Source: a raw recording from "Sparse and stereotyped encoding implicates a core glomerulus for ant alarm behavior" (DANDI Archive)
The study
The authors image odour-evoked calcium responses in the antennal lobe, the brain's first smell centre, of living clonal raider ants (Ooceraea biroi). They ask how alarm pheromones are represented across glomeruli and how alike this is between individuals.

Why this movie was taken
It is one of many recordings in which ants get alarm pheromones, general odorants or paraffin oil (negative control). This one belongs to the general odorant set: 48% ethylpyrazine, given from 2.3 to 7.3 s to a 60-day-old worker. GCaMP6s in olfactory sensory neuron axons brightens as calcium rises. The right antennal lobe was imaged by two-photon microscopy at 0.83 volumes per second; up is lateral, right is anterior, though the picture may be rotated or mirrored. Left panel: fluorescence, dim planes brightened. Right panel: rise over the first two volumes, black 0% or less to white +306%; falls are not shown. Both project 8 of 33 planes (35-140 µm deep, 15 µm apart), so depth is lost and structures between planes may be missed. Pixels 0.385 µm; 40 frames, 0 to 47.18 s. Sideways shifts were corrected, but not depth drift or bleaching; movement can cause speckle, patches or bright edges at right.

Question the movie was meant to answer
Does fluorescence in the antennal lobe change around the odour, and if so where, when and for how long?

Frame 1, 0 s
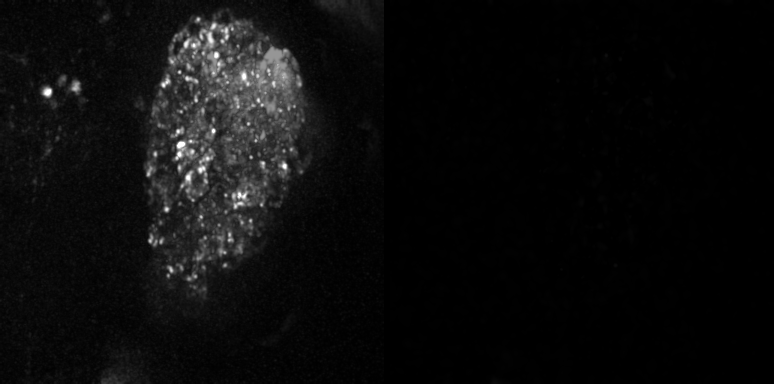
The antennal lobe is at rest, before any odour has arrived. Axons of olfactory sensory neurons run from the antenna into this lobe and end in glomeruli, compact knots of synapses. In insects generally, neurons with the same odorant receptor converge on the same glomerulus, where they contact projection neurons and local interneurons; clonal raider ants have about 500 glomeruli. When an odour opens receptor channels, spikes reach the terminals, calcium enters through voltage-gated channels, and GCaMP6s brightens. The signal therefore reports the sensory input to the lobe, not its output. Ethylpyrazine, given here as a general odorant, will test which glomeruli receive that input and for how long.

GCaMP6s fills an elongated lobe packed with granular, punctate neuropil, with a smoother, brighter region near its anterior-lateral edge. This brightness reflects reporter amount and axon density as well as resting calcium, so bright spots are not necessarily active, and some may be autofluorescent or aggregated reporter. The few bright bodies outside the lobe cannot be identified from this frame. The change map is almost black, showing no clear calcium rise, but this volume helps define the baseline, so a near-zero value is expected and weak spontaneous activity is not excluded.

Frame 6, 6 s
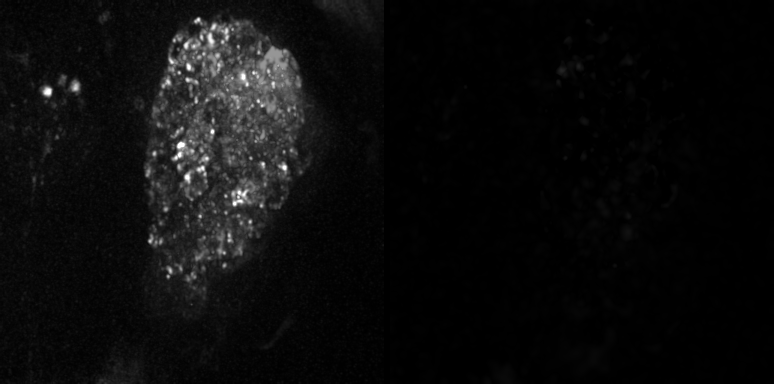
The sensory axons show no clear, sustained calcium response, although the odour has been on for almost four seconds by this volume. This silence is not yet evidence that the neurons ignore ethylpyrazine. GCaMP6s rises within a fraction of a second to about a second, but odour also has to travel from the vial to the antenna; in a later study of this preparation the first five volumes, up to about 5 s, served as the baseline before responses were typically detected (PMC11265976). The change map shows only faint specks and small patches: near the medial end as the odour starts, then mostly near the lateral end, without holding one glomerulus-like shape.

Some lateral puncta look different now than at the start, but the pattern of puncta also changed between the two volumes before the odour. Slight brain movement, shifting small bright structures in depth, is therefore more likely than odour-driven firing.

Ethylpyrazine may still be on its way, or may be exciting few receptor types in the sampled planes, or only weakly. Because the map runs to +306%, a modest rise would look nearly black, and active glomeruli between planes could be missed, so a small response is not excluded.

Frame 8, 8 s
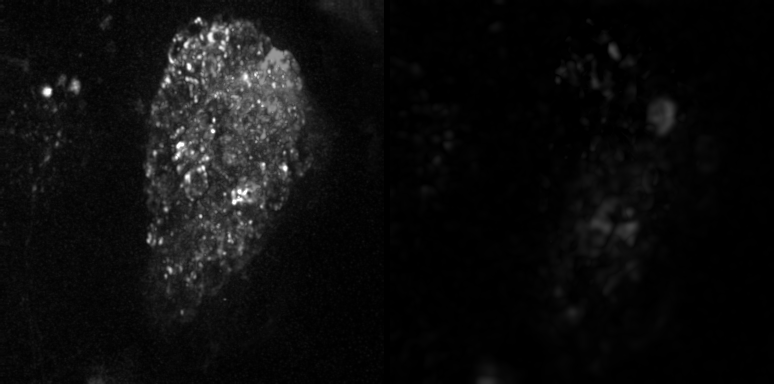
One glomerulus may now be receiving sensory input, but the brain has moved too, so this is not yet secure. A rounded, glomerulus-like patch at the anterior edge, lateral to mid-lobe, rises by about 13% in the 7 s volume and by about half by 8 s. Calcium entering axon terminals that share a receptor would produce such a filled, compact shape, and growth over two volumes suits GCaMP6s. A smaller elongated patch near the lateral end appears in the same two volumes and could be a second, weaker input.

A cluster of patches in the medial half also flares at 8 s. However, the medial end of the lobe has changed appearance, a thin process outside it has faded, and new specks appear in tissue outside it. This suggests a depth shift, which could explain many patches, especially medially.

The rise starts about as the odour ends. Slow odour delivery, gradual calcium build-up or an odour-offset response could explain that. Persistence and decay in one place would favour calcium; a lasting change or abrupt reversal with the lobe's outline would favour movement.

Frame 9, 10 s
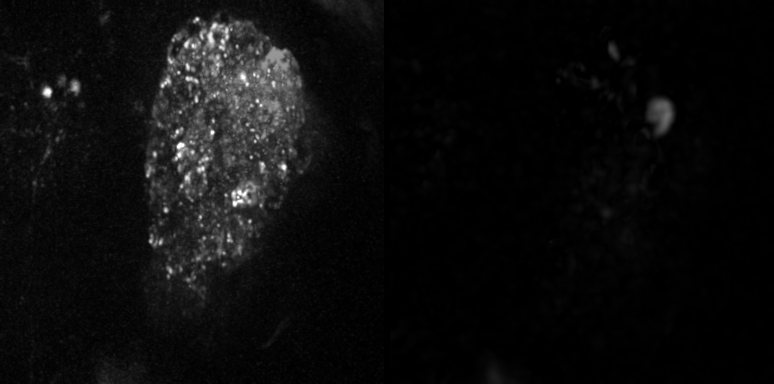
One glomerulus at the anterior edge now looks genuinely active: its sensory axon terminals probably hold raised calcium more than two seconds after the odour ended. Its patch has stayed in the same place since 8 s, brightened, and filled into a compact, comma-shaped body with a sharp edge. The smoother, brighter neuropil lateral to it shows no matching rise, so the change is local. The notch may be a neighbouring unresponsive glomerulus, or the glomerulus's own shape.

The medial cluster has almost vanished, while the thin process outside the medial end has reappeared. The brain has probably moved back toward its earlier depth, so the medial patches now look like movement rather than sensory input. The elongated lateral patch has dimmed only slightly and stays in place, so a weak second input there remains possible; the other lateral specks stay faint and uncertain.

Continued growth of the anterior glomerulus after odour offset could reflect lingering odour at the antenna, prolonged receptor firing or an offset response; slow GCaMP6s decay alone would prolong the signal but not increase it.

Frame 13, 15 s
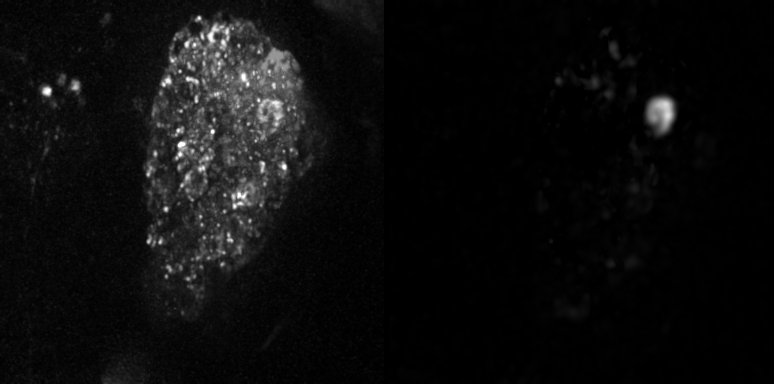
The same anterior glomerulus is still gaining calcium more than seven seconds after the odour ended. Its rise grows from volume to volume, going from under half to most of the map's range, and it now stands out in the fluorescence itself as a ring-like body. The medial end of the lobe has shifted in appearance again at 15 s, yet this glomerulus keeps climbing in place, which makes movement an unlikely cause.

GCaMP6s lag alone cannot explain so long a climb, so calcium entry probably still outpaces removal. Lingering odour or prolonged receptor firing could sustain it; a brief offset burst now fits less well.

The rim is brighter than the core. In other insects, sensory axons often end mainly in a glomerulus's outer layer, so the notch may be part of this glomerulus's own structure. No neighbour joins in convincingly: nearby arcs and lateral specks stay faint, suggesting narrow input in the sampled planes.

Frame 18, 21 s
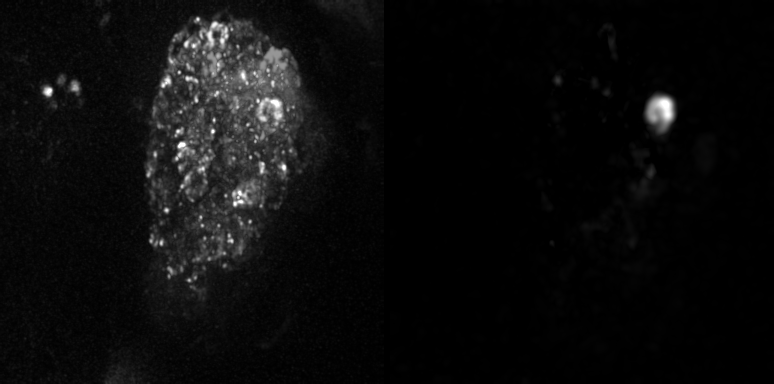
The active glomerulus has stopped climbing and is levelling off more than 13 seconds after the odour ended. Its sensory terminals gain calcium until about 18 to 19 s, reaching an average rise of roughly 200%, then change little by 21 s, so supply of calcium to the terminals and its removal may be close to balance. The anterior side of its rim is at the top of the map's range from 18 s, which could hide a further rise there.

The patches at the lobe's medial end come and go between volumes while this glomerulus stays high, further separating its calcium signal from brain movement. Its border does not spread and its core remains dimmer, fitting one set of axons ending mostly in the outer layer. No neighbour joins it convincingly, and the elongated lateral patch has faded.

Concentrated ethylpyrazine may linger around the antenna or clear slowly from the fluid around its sensory dendrites. Continued receptor drive is not the only explanation: in fly sensory terminals a 5 s odour can add a delayed release from internal calcium stores, and responses last tens of seconds (PMC3226658).

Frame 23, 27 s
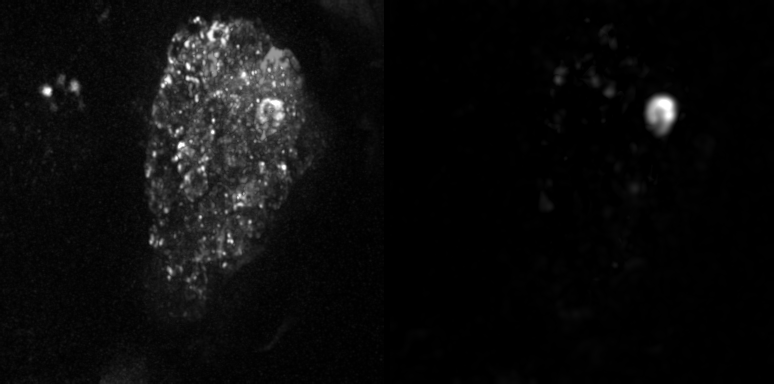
The active glomerulus is on a plateau, with its sensory terminals holding high calcium about 19 seconds after the odour ended. Its rise changes little from 22 s onward, apart from a brief upward fluctuation at 23 s; its anterior-lateral rim is at the top of the map's range, so any further climb there is hidden. GCaMP6s normally dims over a few seconds once calcium falls, so holding this level means calcium is still raised, probably because its supply roughly matches removal. Lingering ethylpyrazine, prolonged receptor firing or calcium released from stores inside the terminals could provide that supply, and this movie cannot separate them.

The response stays confined to this glomerulus, with the same dimmer core and notch. Faint specks become more numerous near the lateral end, but they stay scattered while the medial end of the lobe changes appearance and a bright cluster in the medial half dims. Slow depth drift explains these changes better than recruitment of new sensory axons.

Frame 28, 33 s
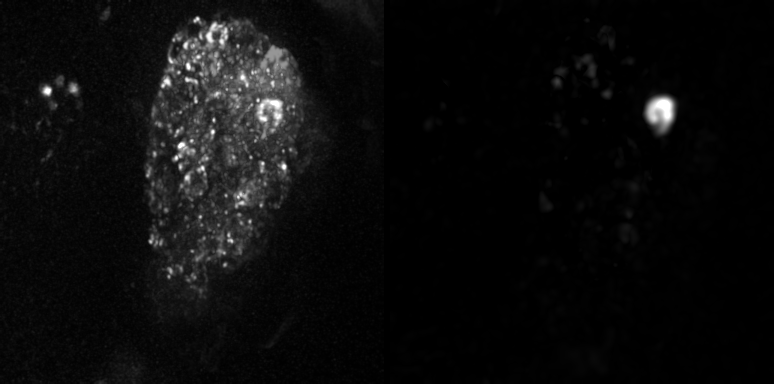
The active glomerulus shows no sign of recovery: its sensory terminals still hold high calcium about 25 seconds after the odour ended. Their signal is flat until 30 s, then jumps from about 213% to 245% in a single volume at 31 s and has begun to fall back by 33 s. The dim core brightens together with the rim, so a small depth shift is a likelier cause than calcium creeping upward, although a brief increase cannot be excluded.

This persistence does not by itself show that ethylpyrazine is still driving the receptors. In flies, calcium in sensory terminals stays high even while the neurons' firing adapts (PMC6581506), whereas inhibition by GABA can shorten terminal responses to strong odours (PMC4994068). Either lingering odour, continued firing or slow calcium handling inside the terminals could hold the signal up here.

The dimmer core and notch remain visible, and no neighbour is clearly recruited. The lateral specks strengthen until 31 s, then weaken slightly, while a fine strand appears outside the lobe's posterior edge and the medial tip fades. Depth drift explains these changes better than new sensory input.

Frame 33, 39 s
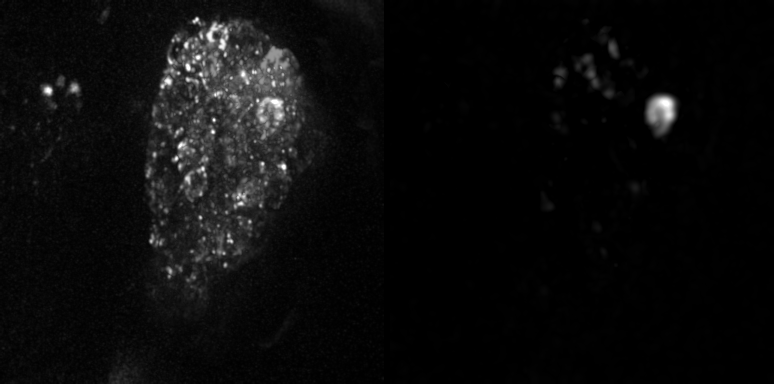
The active glomerulus dips and then partly regains its signal, so a true recovery of its sensory terminals is not established. Their average rise falls from about 237% at 33 s to 179% at 36 s, then climbs to 191% by 39 s, still close to the level held before. Because part of the rim was off-scale, the fall at 33 s is probably larger than it appears.

Brain movement probably contributes to the dip. The elongated patch near the lobe's lateral end, almost invisible since about 24 s, returns abruptly at 34 s and is stronger by 38 to 39 s, just as the glomerulus dims. Opposite changes in separate parts of the lobe fit a shift in depth. The whole lobe has also dimmed slowly, as bleaching or drift would produce. Fading receptor drive, adaptation or presynaptic inhibition could still account for part of the dip, but calcium removal overtaking supply would not readily explain the partial rebound.

The core and notch stay dimmer than the rim, and the glomerulus's border does not change. Other lateral patches also strengthen by 39 s. They could be weak input to other glomeruli, but their appearance during a shift makes this uncertain.

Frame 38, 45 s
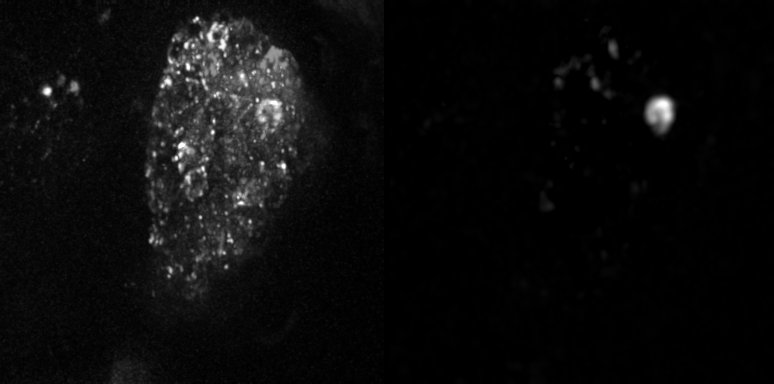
The active glomerulus keeps its high calcium about 38 seconds after the odour ended, with no recovery during this interval. Its average rise fluctuates between about 190% and 203% from 39 to 45 s, and part of the anterior rim stays at the top of the map's range. The dimmer core and notch persist, so the same part of the glomerulus remains most active.

The brain moves at 41 to 42 s: a bright cluster in the medial half dims, faint medial patches appear and the thin process outside the lobe fades, then all largely reverse by 44 to 45 s. The glomerulus stays bright throughout, so its calcium signal is not a product of this movement. Continued receptor drive could hold it up, but so could calcium released from stores inside the terminals, which this movie does not report.

The fainter lateral specks weaken overall, while the elongated patch and a few others stay in place. They remain much weaker than the active glomerulus and are not convincing as newly recruited glomeruli.

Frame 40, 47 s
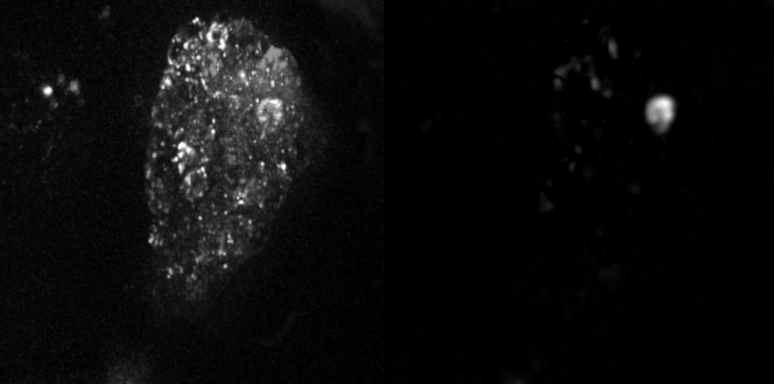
The active glomerulus has still not recovered when the recording ends, so its sensory terminals hold high calcium about 40 seconds after the odour stopped. Its average rise is about 184% at 47 s, no lower than during the 36 s dip; the slight dimming since its plateau is about as large as the dimming of the whole lobe, so it need not mean falling calcium. The faint patches that change toward the medial end still look like movement, and the lateral patches remain uncertain.

Across the movie, calcium rises convincingly in one glomerulus in the sampled planes, from about 7 to 8 s, climbs for over ten seconds, then stays high with only fluctuations that movement and bleaching could explain. Lingering ethylpyrazine, prolonged receptor firing or slow calcium release within the terminals could sustain it. This trial alone cannot prove that the odour caused the rise, but in another ethylpyrazine trial of the same ant apparently the same glomerulus begins to rise in the same volume and also stays high to the end, so coincidence is unlikely. Paraffin oil controls are still needed. Weak responses, or glomeruli between planes, could have been missed.

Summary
In insects generally, olfactory sensory neurons sharing a receptor send their axons to one glomerulus. Spikes open calcium channels in the terminals and GCaMP6s brightens, reporting input to the antennal lobe. Ethylpyrazine was given from 2.3 to 7.3 s, yet no clear, sustained rise appeared by 6 s. From about 7 to 8 s, the terminals of one glomerulus at the anterior edge, lateral to mid-lobe, began to gain calcium. They formed a compact, notched patch by 10 s and a bright ring-like body by 15 s. Calcium levelled off from about 18 to 19 s at an average rise of roughly 200%, with the rim partly off-scale. It jumped briefly at 31 s and dipped at 36 s, probably with depth shifts, and was still near 185% at 47 s. The terminals therefore stayed loaded with calcium for some 40 s after the odour, through lingering odour, prolonged receptor firing or release from internal stores. The brain shifted repeatedly, but the signal stayed in place, so movement is an unlikely cause. Medial patches came and went with movement. Some lateral patches stayed in place but were weak, and did not repeat clearly in another trial of this ant.

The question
Largely answered. Fluorescence changes around the odour: one glomerulus at the anterior edge, lateral to mid-lobe, brightens from about 7 to 8 s, climbs until roughly 18 to 19 s and stays high through 47 s. The 0 s frame shows no clear rise, 10 s the early patch, 21 s the strong response, and 39 and 47 s its persistence. The location and long duration are clear in the sampled planes. Movement coincided with the onset, but in another ethylpyrazine trial of the same ant apparently the same glomerulus starts to rise in the same volume and also stays high, so the odour is the likely cause. The end was not recorded, and no paraffin oil trial was compared. Weak responses, decreases and glomeruli between planes could have been missed.

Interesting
1. The glomerulus responds late and does not clearly recover. In the same ant, 3-hexanone raised calcium in another glomerulus by about 5 s, so a delay common to all odours does not explain everything; ethylpyrazine may arrive or leave slowly, or its neurons may respond slowly. In flies, terminal responses to a 5 s odour can last tens of seconds with help from internal calcium stores (PMC3226658). Confidence is high in the persistence and low in the cause. Measure odour at the antenna with a photoionization detector, record from the sensilla, extend imaging and block store release.

2. Calcium rises more in the rim, especially anteriorly, than in the core. Sensory axons may end mainly in an outer layer, as in honeybees (PMC4148592), leaving the core to other neurons. Confidence is moderate, because projection and depth shifts could alter the pattern. Image this glomerulus in finely spaced planes, then stain axons and synapses.

3. The smooth, bright neuropil just lateral to the active glomerulus shows no matching rise. It may be a differently tuned glomerulus with dense axons or high resting calcium. Confidence is high that it lacks a strong rise, but low in its identity. Test an odour panel, and compare GCaMP6s with a calcium-insensitive marker.

